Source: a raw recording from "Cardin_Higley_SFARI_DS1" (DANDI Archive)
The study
The authors used widefield calcium imaging of the neocortex in awake, head-fixed mice to compare large-scale activity in control, MeCP2 knock-down and MeCP2 overexpression animals. MeCP2 regulates gene expression; its loss causes Rett syndrome and its excess MECP2 duplication syndrome.

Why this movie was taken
It is one of many recordings, not chosen for its content. Male mouse 03, CRISPR control group; no stimulus listed. Dorsal neocortex, both hemispheres from above. GCaMP brightens with pooled neural activity; each pixel pools many cells. The authors corrected for blood flow. Left: fluorescence, fixed contrast, gamma 0.7. Right: dF/F against each pixel's mean in this clip, black -2.9%, white +4.9%, smoothed, dim and noisy pixels damped. Midline and rear-vein changes are likely residual blood signal; mottling is noise. 200 frames, 0.3 s apart (three raw frames averaged), 0 to 59.7 s, from within a longer session. Every 4th image line was used, then enlarged. No motion or bleaching correction was added; orientation may be rotated or mirrored; scale not recorded. Wheel speed is 0 in every 2 s bin; face movement (0-100 session scale) is 9-34, except 48 at 38-40 s.

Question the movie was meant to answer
Does cortical fluorescence change over this minute, where and when, and does any change accompany the recorded face movement?

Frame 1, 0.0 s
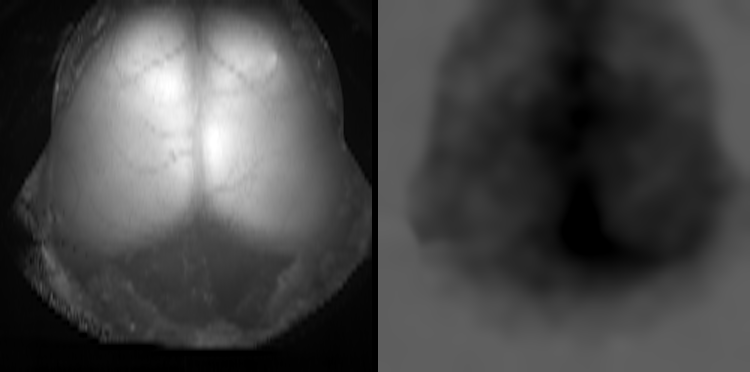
The neocortex of this awake, still mouse starts the minute in a relatively low-activity state: both hemispheres sit a percent or two below their own clip average, so the pooled signal must rise above this level later. The deficit is broad and roughly bilateral, as expected if a shared influence sets cortical excitability rather than one area acting alone. The deepest dip follows the midline and widens at its rear end, where large veins run, so it probably reflects residual blood signal more than silent neurons.

The raw view shows the two hemispheres divided by the midline, crossed by surface vessels, with dim non-cortical tissue behind them. Resting brightness there mostly reflects indicator expression and optics, not firing. When neurons spike, calcium enters and GCaMP brightens; each pixel sums many cell bodies and their processes. In other awake-mouse studies, spontaneous activity sweeps across linked areas of both hemispheres and often tracks arousal and facial movement, through neuromodulatory, thalamic and callosal inputs.

This control animal carries no MeCP2 manipulation, so it samples ordinary spontaneous dynamics. The wheel stays still throughout, leaving face movement as the recorded behaviour to compare. A single frame cannot say whether the low state is a brief trough or part of a slow drift.

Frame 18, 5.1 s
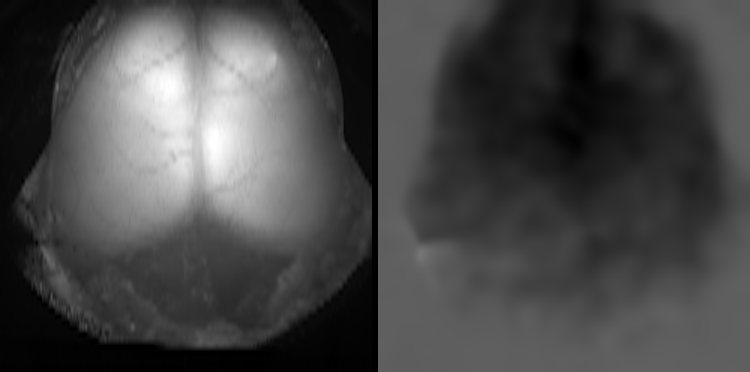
The cortex stays in its low state through the first five seconds, drifting up slightly and then dipping, so pooled activity fluctuates over seconds without yet leaving that state. Both hemispheres average about 1.7% below their clip mean at first, climb only to about 1% below it by 4.2-4.8 s, and lose most of that gain by 5.1 s. This drop is strongest in frontal and medial cortex on both sides, while posterior cortex keeps more of its gain. It is only about twice the usual frame-to-frame fluctuation. Loss of shared excitatory or neuromodulatory drive, with callosal coupling between hemispheres, could produce such symmetry; residual blood signal could contribute too.

The deep dip at the rear midline lifts from the display floor to about 1% below average by 4.2 s and does not return when the frontal cortex dims. That separate time course supports a venous rather than neuronal source there.

Face movement is 18 for the first four seconds and averages 29 in the 4-6 s bin, which includes the end of this interval. The 2 s average cannot say whether the face is already moving at 5.1 s.

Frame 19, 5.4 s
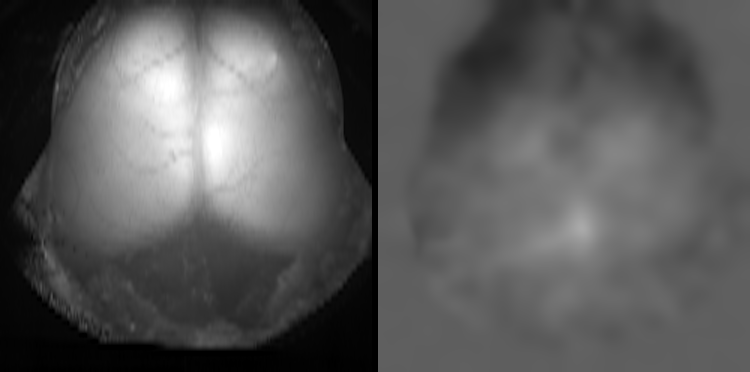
The cortex rebounds abruptly: within one 0.3 s step, medial and central areas of both hemispheres go from about 2% below average to about half a percent above. The two hemispheres rise together, with matching patches beside the midline, while anterolateral frontal cortex on both sides recovers less and stays more than 1% below average. A synchronous volley of spiking, probably recruited through shared thalamic input and callosal links, would load GCaMP with calcium this quickly. The cortex had been low for five seconds, so this is a burst out of a quiet state rather than only recovery from the 5.1 s dip.

The highest level, nearly 2% above average, sits at the rear midline and extends along the posterior cortical border on one side, the course expected of large veins. Its rise with the cortex weakens my earlier argument from separate timing; blood signal remains likely there, perhaps mixed with retrosplenial activity or light scattered from neighbouring cortex. The image does not shift measurably sideways, so brain movement in that plane is an unlikely cause.

Face movement averages 29 in this 4-6 s bin, up from 18, so the burst may accompany a facial movement. The bin cannot tell which came first.

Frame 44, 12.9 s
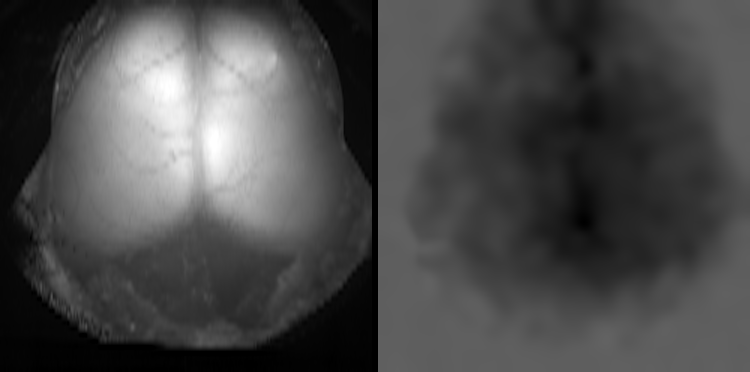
The cortex fails to hold its rebound. The burst peaks at 5.7 s, still with anterolateral frontal cortex lagging, and by 6.6 s both hemispheres have fallen to about 2% below average. They stay low through 12.9 s apart from partial recoveries near 7.8 and 10.5-11.4 s. The rise was therefore a transient burst, not a change of state. When spiking synchrony drops, neurons pump calcium out and GCaMP dims over a fraction of a second to seconds, which fits this fall. The hemispheres move largely together, so shared thalamic or neuromodulatory drive is probably waxing and waning. The recoveries differ in place: posterior cortex leads at 7.8 s, frontal cortex at 10.5 s.

The rear midline is the least dimmed region at 6.6 s, then sinks to near the display floor by 9-10.5 s, spreading along the posterior border as the cortex partly recovers. This mismatch restores the case for a largely venous signal there.

Face movement drops from 29 in the bin that held the burst to 20 and then 12-18, and no comparable burst occurs while it is lower. That fits a link between face movement and bursts, though one example is weak evidence.

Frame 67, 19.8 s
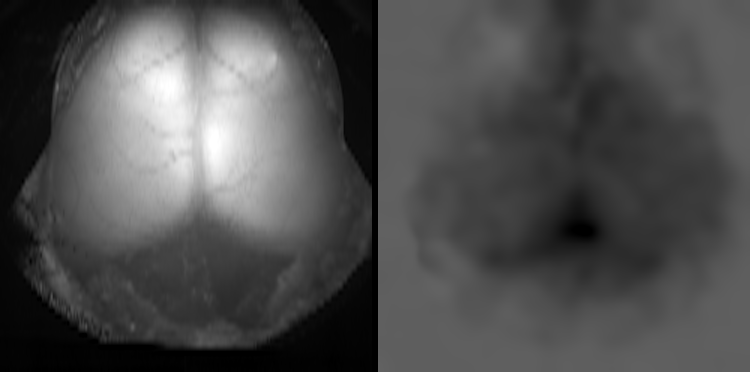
The cortex stays in its low state, but its frontal areas begin to fire briefly on their own. Most of both hemispheres fluctuates between about 0.8 and 1.7% below average, so the partial recoveries near 15.0, 16.2 and 18.3-18.6 s are swings in shared drive rather than a steady climb. At 17.1 s a pair of anterolateral frontal patches rises to about half a percent above average while central cortex stays 1% below. They lie at matching places in the two hemispheres and are gone by the next frames, as a brief volley in anterolateral motor or orofacial cortex would look. Medial frontal cortex also brightens, on one side at 16.2 s and in paired patches at 18.6 s, though these are small enough that noise may contribute. By 19.8 s anterolateral frontal cortex is again near average while central and posterior cortex has slipped back, so the frontal lag at 5.4 s was not a fixed order.

The rear midline stays near the display floor through these swings, and its dip spreads along the posterior border, further supporting a venous source.

Face movement is low, 9-12 until 18 s and then 17, so this frontal firing does not need much recorded face movement.

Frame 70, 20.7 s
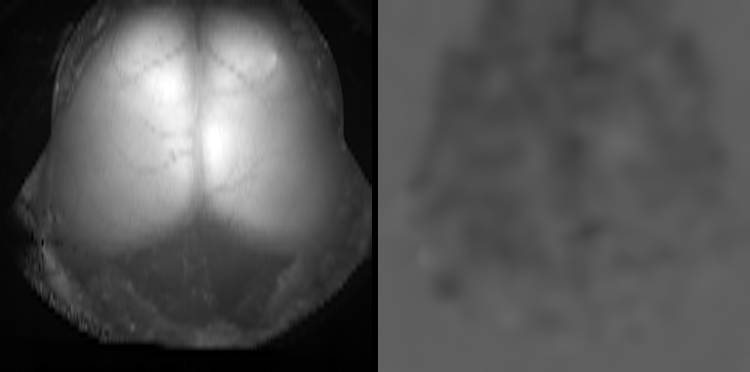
The cortex produces a second brief, bilateral burst, stronger than the one at 5.4 s, and loses it almost at once. It starts at 20.1 s, when both hemispheres rise from about 1% below average to just above it and paired anterolateral frontal patches reach about 1%. At 20.4 s those patches have stopped growing, and activity peaks at 2-2.5% in paired patches of central cortex beside the midline, probably medial motor or adjoining somatosensory areas, with a weaker rise across the rest. The lead therefore passes from frontal to central cortex within 0.3 s. Matched foci suggest synchronous firing linked by callosal or shared thalamic input. By 20.7 s both hemispheres are slightly below average, with only a faint remnant of one focus.

That drop is fast for calcium clearance alone in many GCaMP variants, so imperfect blood correction may contribute; no sideways image shift is measurable. The rear midline lags the cortex at 20.1 s, then climbs from near the display floor to almost 1% above average within 0.6 s, so its signal is not purely slow venous drift as I had leaned toward.

Face movement is 19 in this bin, barely above the 17 before it, so this burst has no clear facial match.

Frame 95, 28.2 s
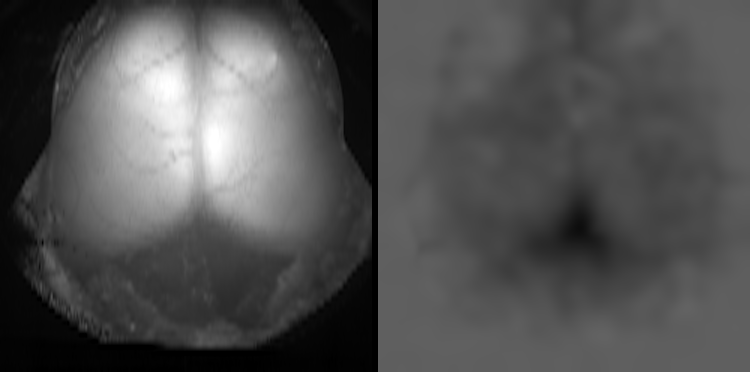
After the 20.4 s burst the cortex returns to its low state, and its clearest activity is now frontal. By 21.9 s central and frontal areas of both hemispheres sit about 1.3% below average, close to the level before the burst. From 23.1 s anterolateral frontal cortex repeatedly recovers to about average while central cortex stays 0.5-1.5% low. At 26.4 s matched anterolateral bands in both hemispheres reach about 1.5% above average, well beyond frame-to-frame noise, with central cortex still half a percent low. They are gone by 27.0 s. Brief synchronous firing in anterolateral motor or orofacial cortex is the likely source, so this network can be active without the medial areas of the two bursts. Most cortex touches its average at 27.3-27.6 s without a burst, then settles about half a percent low by 28.2 s.

The rear midline, less than 1% low at 21.9 s, darkens to near the display floor by 24.6-25.8 s, spreads along both posterior borders, then partly recovers. This slow course supports a venous source, perhaps delayed blood-volume change after the burst.

Face movement is 10-11 from 22 to 26 s and 16 from 26 to 28 s, so the frontal bands arise while recorded face movement is low.

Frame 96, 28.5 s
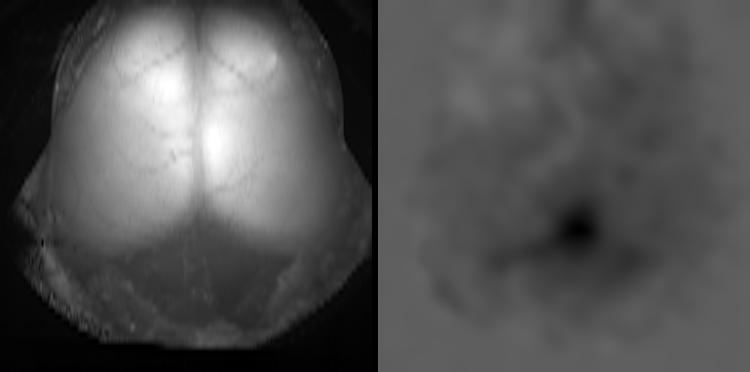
The cortex stays in its weakly active phase, with at most a slight, lopsided gain in one hemisphere. Frontal and anterolateral areas on that side gain about a third of a percent, to just above their average, while the opposite hemisphere remains about half a percent below. Neurons there may be firing a little more together, perhaps in motor or anterior somatosensory areas. The bursts at 5.4 and 20.4 s involved both hemispheres, so shared drive would explain this change less well than local input. Still, the gain is within frame-to-frame noise, and one step cannot show that it lasts.

The thin curved streak beside the midline is more likely a vessel edge or noise than a band of active cortex. The rear midline stays close to the display floor in a more compact spot while frontal cortex brightens, so its source is again at least partly separate, probably venous.

Face movement averages 31 in the 28-30 s bin that contains this frame, about double the 16 of the bin before. The face may therefore be starting to move, but the bin is too coarse to say whether it has done so by now.

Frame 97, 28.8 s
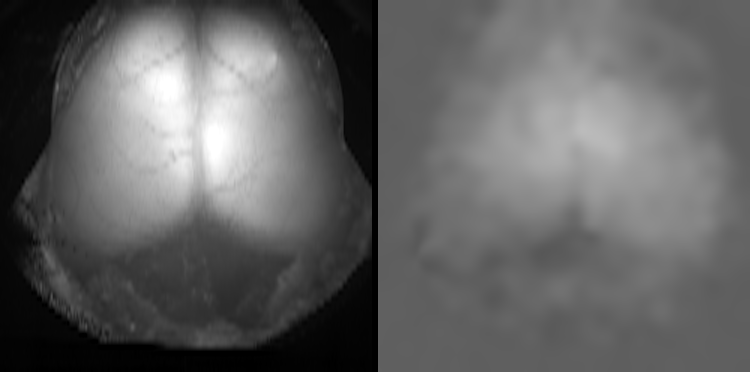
The cortex fires a third brief, bilateral burst, the broadest so far. Within 0.3 s most of both hemispheres goes from about half a percent below average to 1-2% above. The peak, nearly 3%, lies in medial central cortex, probably medial motor or adjoining somatosensory areas as at 20.4 s. Shared thalamic or neuromodulatory drive, spread by callosal links, probably recruits both sides together. The two hemispheres gain almost equally, so the lopsided frontal change at 28.5 s was probably not this burst's local source. Anterolateral frontal cortex gains least, as at 5.4 s.

The rear midline jumps from near the display floor to slightly above average in the same step. That is fast for venous volume change alone, and it has now risen with or just after all three bursts. The image does not shift measurably, so imperfect blood correction, scattered cortical light or retrosplenial firing explain it better than sideways brain movement.

The burst falls in a bin where face movement averages 31, the highest so far and about double the bin before. With the 5.4 s burst at 29, two of three bursts now fall in the bins with most face movement, which suggests that bursts and facial movement share an arousal or motor drive.

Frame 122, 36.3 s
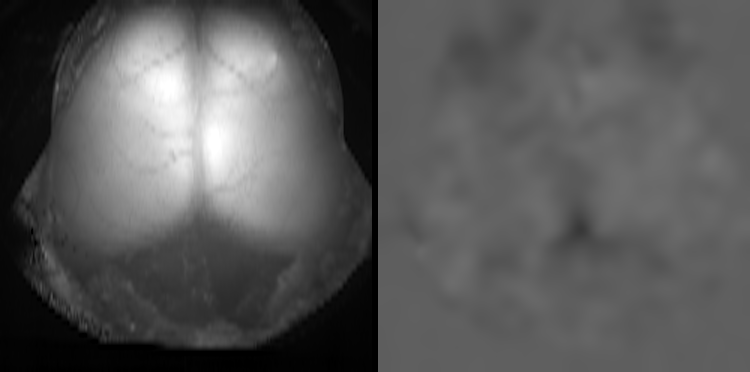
The cortex lets its third burst go over about a second, settles close to average rather than into a trough, then produces a fourth, weaker bilateral rise. The fading is slightly uneven: lateral and posterior cortex of one hemisphere outlasts the other until 29.7 s. By 30.0 s most cortex is within about 0.3% of its average, whereas after the earlier bursts central cortex fell 1-2% below it, so background drive is probably higher. Activity then drifts down, to about 1% below average in central cortex at 34.5 s. It rises by 34.8 s, and at 35.1 s medial central cortex on both sides averages about 1%, with local peaks near 2%, again probably medial motor and adjoining areas. By 36.3 s the rise has mostly gone, leaving anterolateral frontal cortex slightly low.

The rear midline darkens from 31 s and nears the display floor at 34.5 s, the dip spreading along both posterior borders, probably residual venous signal. It brightens by about 1.5% with the 35.1 s rise yet stays below average, so cortical and venous signals overlap there.

Face movement falls from 31 in the burst's bin to 22 and 9, then averages 16 at 34-36 s, so this weaker rise goes with only a modest increase.

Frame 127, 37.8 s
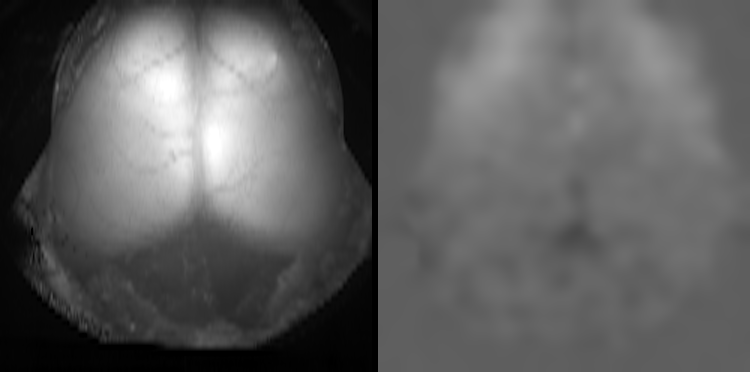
The cortex recruits its anterolateral frontal network again, more strongly and for longer than at 17.1 or 26.4 s. These areas, which lagged in most of the medial bursts, return to about average by 36.6 s, then form matched bands in both hemispheres that reach about 1% at 36.9 s, 1.5% at 37.2 s and 2% at 37.5 s. Medial central cortex dips slightly at first, so a different network is active from the one in the medial bursts. These bands probably include anterolateral motor and orofacial sensorimotor cortex; in trained mice, anterolateral motor cortex stays active while a lick is being planned [PMC8285666].

By 37.8 s the frontal peak eases while a weak rise of about 0.7% reaches lateral and medial cortex. The build-up over a second fits sustained firing better than a single volley. The rear midline stays slightly below average during the peak, and no image shift is measurable, so neural activity is the likelier source.

Face movement averages 30 in this 36-38 s bin, up from 16. The bands therefore grow as the face begins to move more, but the bins cannot separate preparation from movement already under way.

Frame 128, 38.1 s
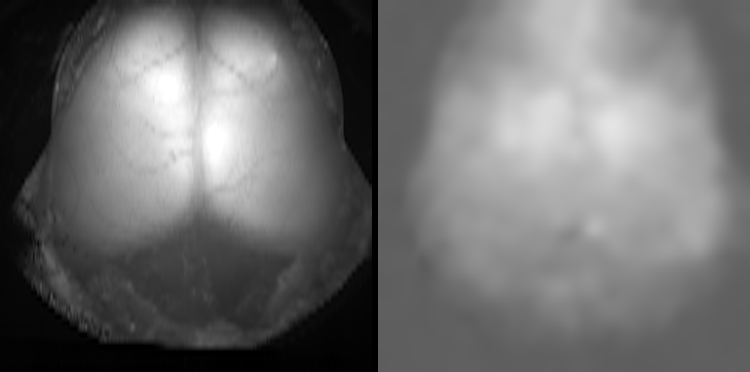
The cortex shifts from the frontal pattern into its strongest burst so far, and nearly all of both hemispheres joins within 0.3 s. Paired areas of medial central cortex, less than 1% above average at 37.8 s, reach about 3.6% with peaks near 4%, and medial frontal cortex reaches about 3%. Lateral and posterior areas gain about 1.5%. The anterolateral bands that led do not grow and are now among the weaker areas, so the burst probably recruits the medial motor and adjoining somatosensory network of earlier bursts through shared thalamic or neuromodulatory drive, rather than simply extending the frontal activity.

The burst falls at the start of the 38-40 s bin, when face movement averages 48, after 30 in the bin before. Facial sensorimotor activity and arousal may both contribute; in other mice, cholinergic and noradrenergic axons across the dorsal cortex become active with whisker movement [PMC10238096].

Some of the gain may not be neuronal: the rear midline jumps by about 2%, unevenly, and tissue behind the cortex brightens too. No image shift is measurable, so residual blood signal or scattered light is a better explanation than sideways brain movement. The symmetric medial peaks still favour mainly neural activity.

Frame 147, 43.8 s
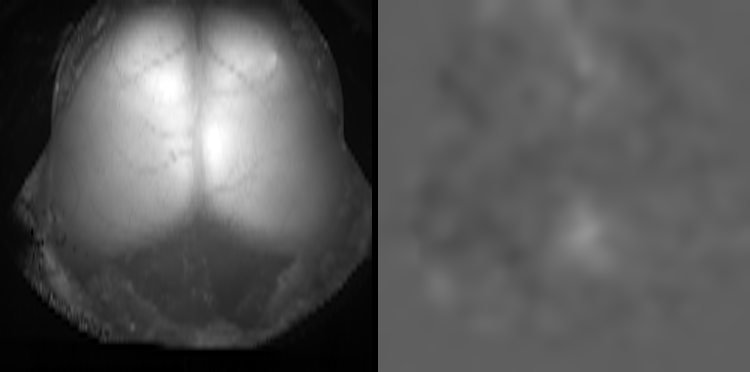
The cortex carries the burst to a higher peak and then lets it go in two stages, making this the largest event so far. At 38.7-39.0 s the paired medial central areas, probably motor and adjoining somatosensory cortex, reach nearly 5% above average, and more at their centres where the display saturates. Lateral areas reach 2.5-3%, posterior areas 3-4%, and anterolateral frontal cortex stays near 2%. The paired foci fade by 39.9 s, but a broad bilateral elevation of about 3% holds until 40.2 s before falling to 2% by 40.8 s and near baseline by 43.2 s. Concentrated sensorimotor firing probably ended first, leaving weaker, arousal-like drive, slow calcium clearance or both.

The peak coincides with the face-movement maximum of 48, and the bin covering most of the decay still averages 29. The bursts at 5.4 and 28.8 s also fell in raised bins (29 and 31), so a pattern is forming, though it cannot show cause.

The midline and rear veins saturate, spread along both posterior borders at 39.9 s, and fade more slowly than the cortex. A blood-volume change is likely there and may inflate the broad elevation. By 43.8 s the cortex is near average, with no trough below it.

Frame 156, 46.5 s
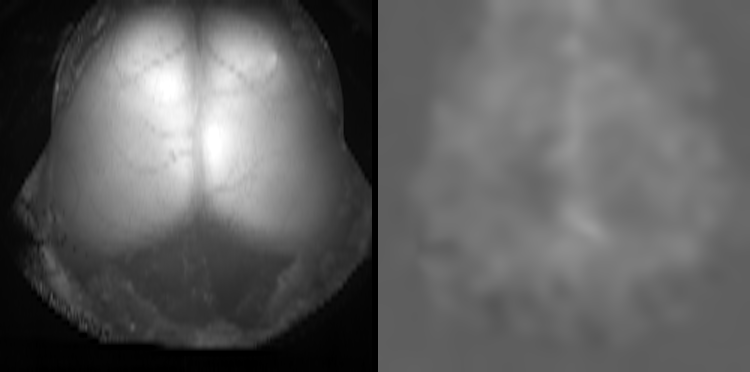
The cortex makes a small, even bilateral rise from a baseline that no longer sits in a trough. Both hemispheres climb from near average to about half a percent above it through 44.1-44.7 s, then within 0.3 s reach about 1.3% at 45.0 s, slightly more medially. The step of about 0.7% is only twice the usual frame-to-frame fluctuation, and no strong paired medial foci form. A diffuse shared drive, perhaps neuromodulatory or thalamic, is therefore more likely than focal motor recruitment. Face movement averages 22 in this bin, a middling value, so an event this small does not need vigorous facial movement.

The decay is uneven: nearly 1% remains at 45.6 s, and by 46.2 s most cortex is within half a percent of average, with paired central-to-posterior patches lowest. By 46.5 s most areas regain about half a percent, too little to call a burst, although this frame already lies in a bin with more face movement (33).

The rear midline stays above average throughout, consistent with a lingering blood-volume change after the large event, and brightens further at 45.0 s, so some of the rise may be non-neuronal.

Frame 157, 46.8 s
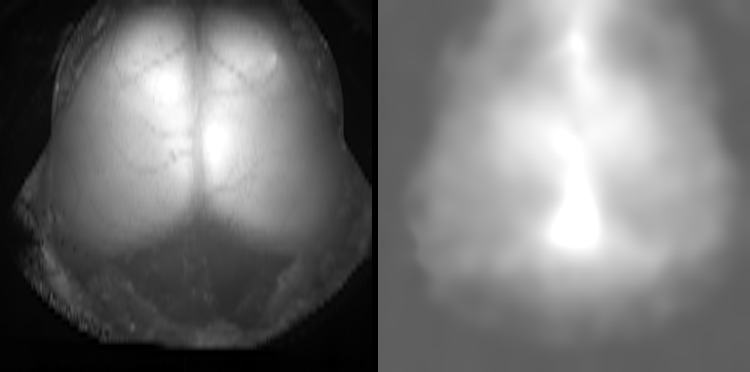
The cortex fires again within 0.3 s, and this burst has the medial focus that the 45.0 s rise lacked. Both hemispheres go from just under 1% above average to roughly 2% laterally and more than 4% in paired medial central areas, probably the motor and adjoining somatosensory network of earlier bursts. Anterolateral frontal cortex again gains least. Shared thalamic or neuromodulatory drive, spread through callosal links, probably recruits both sides together.

The step is as large as the 38.1 s onset. Face movement averages 33 in this 46-48 s bin, up from 22 and second only to 48 at 38-40 s so far, so this burst also coincides with raised facial movement. The match supports a shared motor or arousal drive, although a burst of similar onset size at the higher score shows that size does not simply scale with the bin average.

The rear midline gains most, saturating the display forward into central cortex, and tissue behind the cortex brightens too. The image does not shift measurably. Imperfect blood correction or light scattered from active cortex probably inflates the medial signal, perhaps alongside retrosplenial firing. The flanking paired patches remain the better neural evidence.

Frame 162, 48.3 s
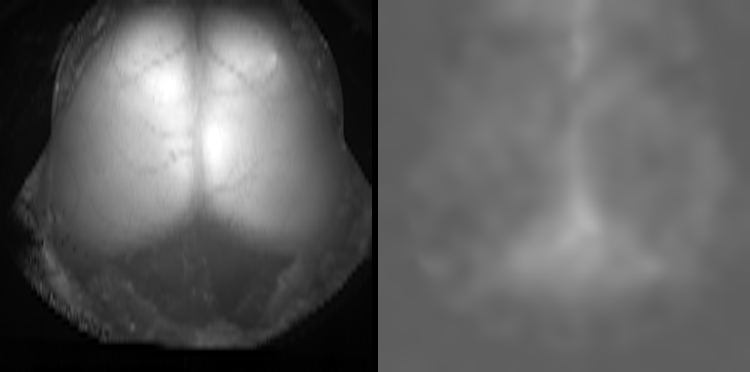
The cortex lets this burst go within about a second, losing the focal medial component first, much as it did after the 39 s event. At 47.1 s the paired central areas, probably motor and adjoining somatosensory cortex, are still about 3.5% above average, and lateral cortex holds near 2%. By 47.4 s the pairing has dissolved into a broad bilateral elevation, nearly 2% centrally and about 1% laterally. Synchronous firing there has probably ended, leaving GCaMP to dim as neurons clear calcium. From 47.7 s most cortex hovers about half to one percent above average, and the slight lift at 48.0 s is too small to call a new burst. As after the other recent bursts, no deep trough follows, so background drive probably remains higher than early in the clip.

The rear midline decays more slowly, and by 48.3 s its remaining signal spreads along both posterior borders while the cortex is nearly flat. That lag and vessel-like layout favour residual venous signal for this tail.

Face movement stays raised, 33 in this bin and 32 in the next, so the cortical burst ends sooner than the 2 s averages can resolve and need not follow every facial movement.

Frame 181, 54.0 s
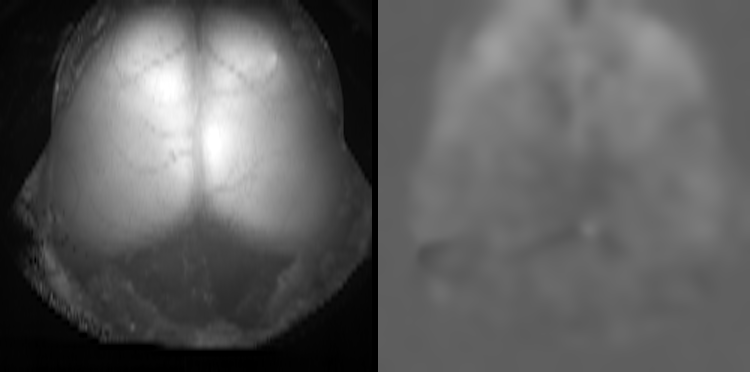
The cortex fires another strong bilateral burst, then winds down and favours its frontal network again. The burst begins by 48.9 s and peaks at 49.2 s, when paired medial central areas, probably motor and adjoining somatosensory cortex, average over 4% above average and lateral cortex about 2%, close to the 39 s event. Face movement is 32 in this bin, so the burst again coincides with raised facial movement. The paired foci are gone by 49.8-50.1 s. A broad elevation of about 1% persists until 52.5 s while face movement averages 28, and eases by 52.8 s as it drops to 16. Weaker arousal-linked firing would explain that shared course, with some residual blood signal.

At 54.0 s anterolateral frontal cortex on both sides reaches about 1.5%, with local peaks near 2%, while medial central cortex stays below 1% and posterior cortex nearer average. This resembles the 37.2 s pattern. As then, it falls in a bin of raised face movement (34), although similar bands at 17.1 and 26.4 s came with scores of 9 and 16, so frontal activity does not simply track this measure.

The rear midline stays near the display ceiling at 50.1 s after the cortical foci fade, again suggesting a venous contribution.

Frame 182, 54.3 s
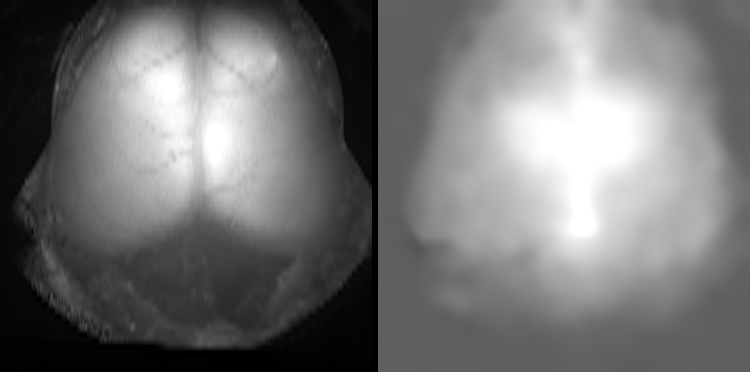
The cortex abruptly hands over from its frontal pattern to a strong medial burst, repeating the order seen at 37.5-38.1 s. Within 0.3 s, medial central areas of both hemispheres, probably motor and adjoining somatosensory cortex, go from under 1% to almost 5% above average, the largest single step of any burst so far. Lateral cortex reaches over 2% and posterior cortex about 3%, while the anterolateral bands active at 54.0 s barely gain. A separate volley, probably shared thalamic or neuromodulatory drive linked by callosal fibres, therefore fits better than spread from the frontal bands. Frontal activity also led just before the 20.4 s burst, but the bands at 17.1 and 26.4 s led to none, so it does not reliably trigger one.

Face movement averages 34 in this bin, up from 16 and exceeded only at 38-40 s, so yet another large burst accompanies raised facial movement.

The rear midline brightens to the display ceiling in the same step, joining the central foci along the midline, and tissue behind the cortex brightens. With no measurable image shift, imperfect blood correction or scattered light probably inflates this medial signal; the foci extending well into both hemispheres remain the better neural evidence.

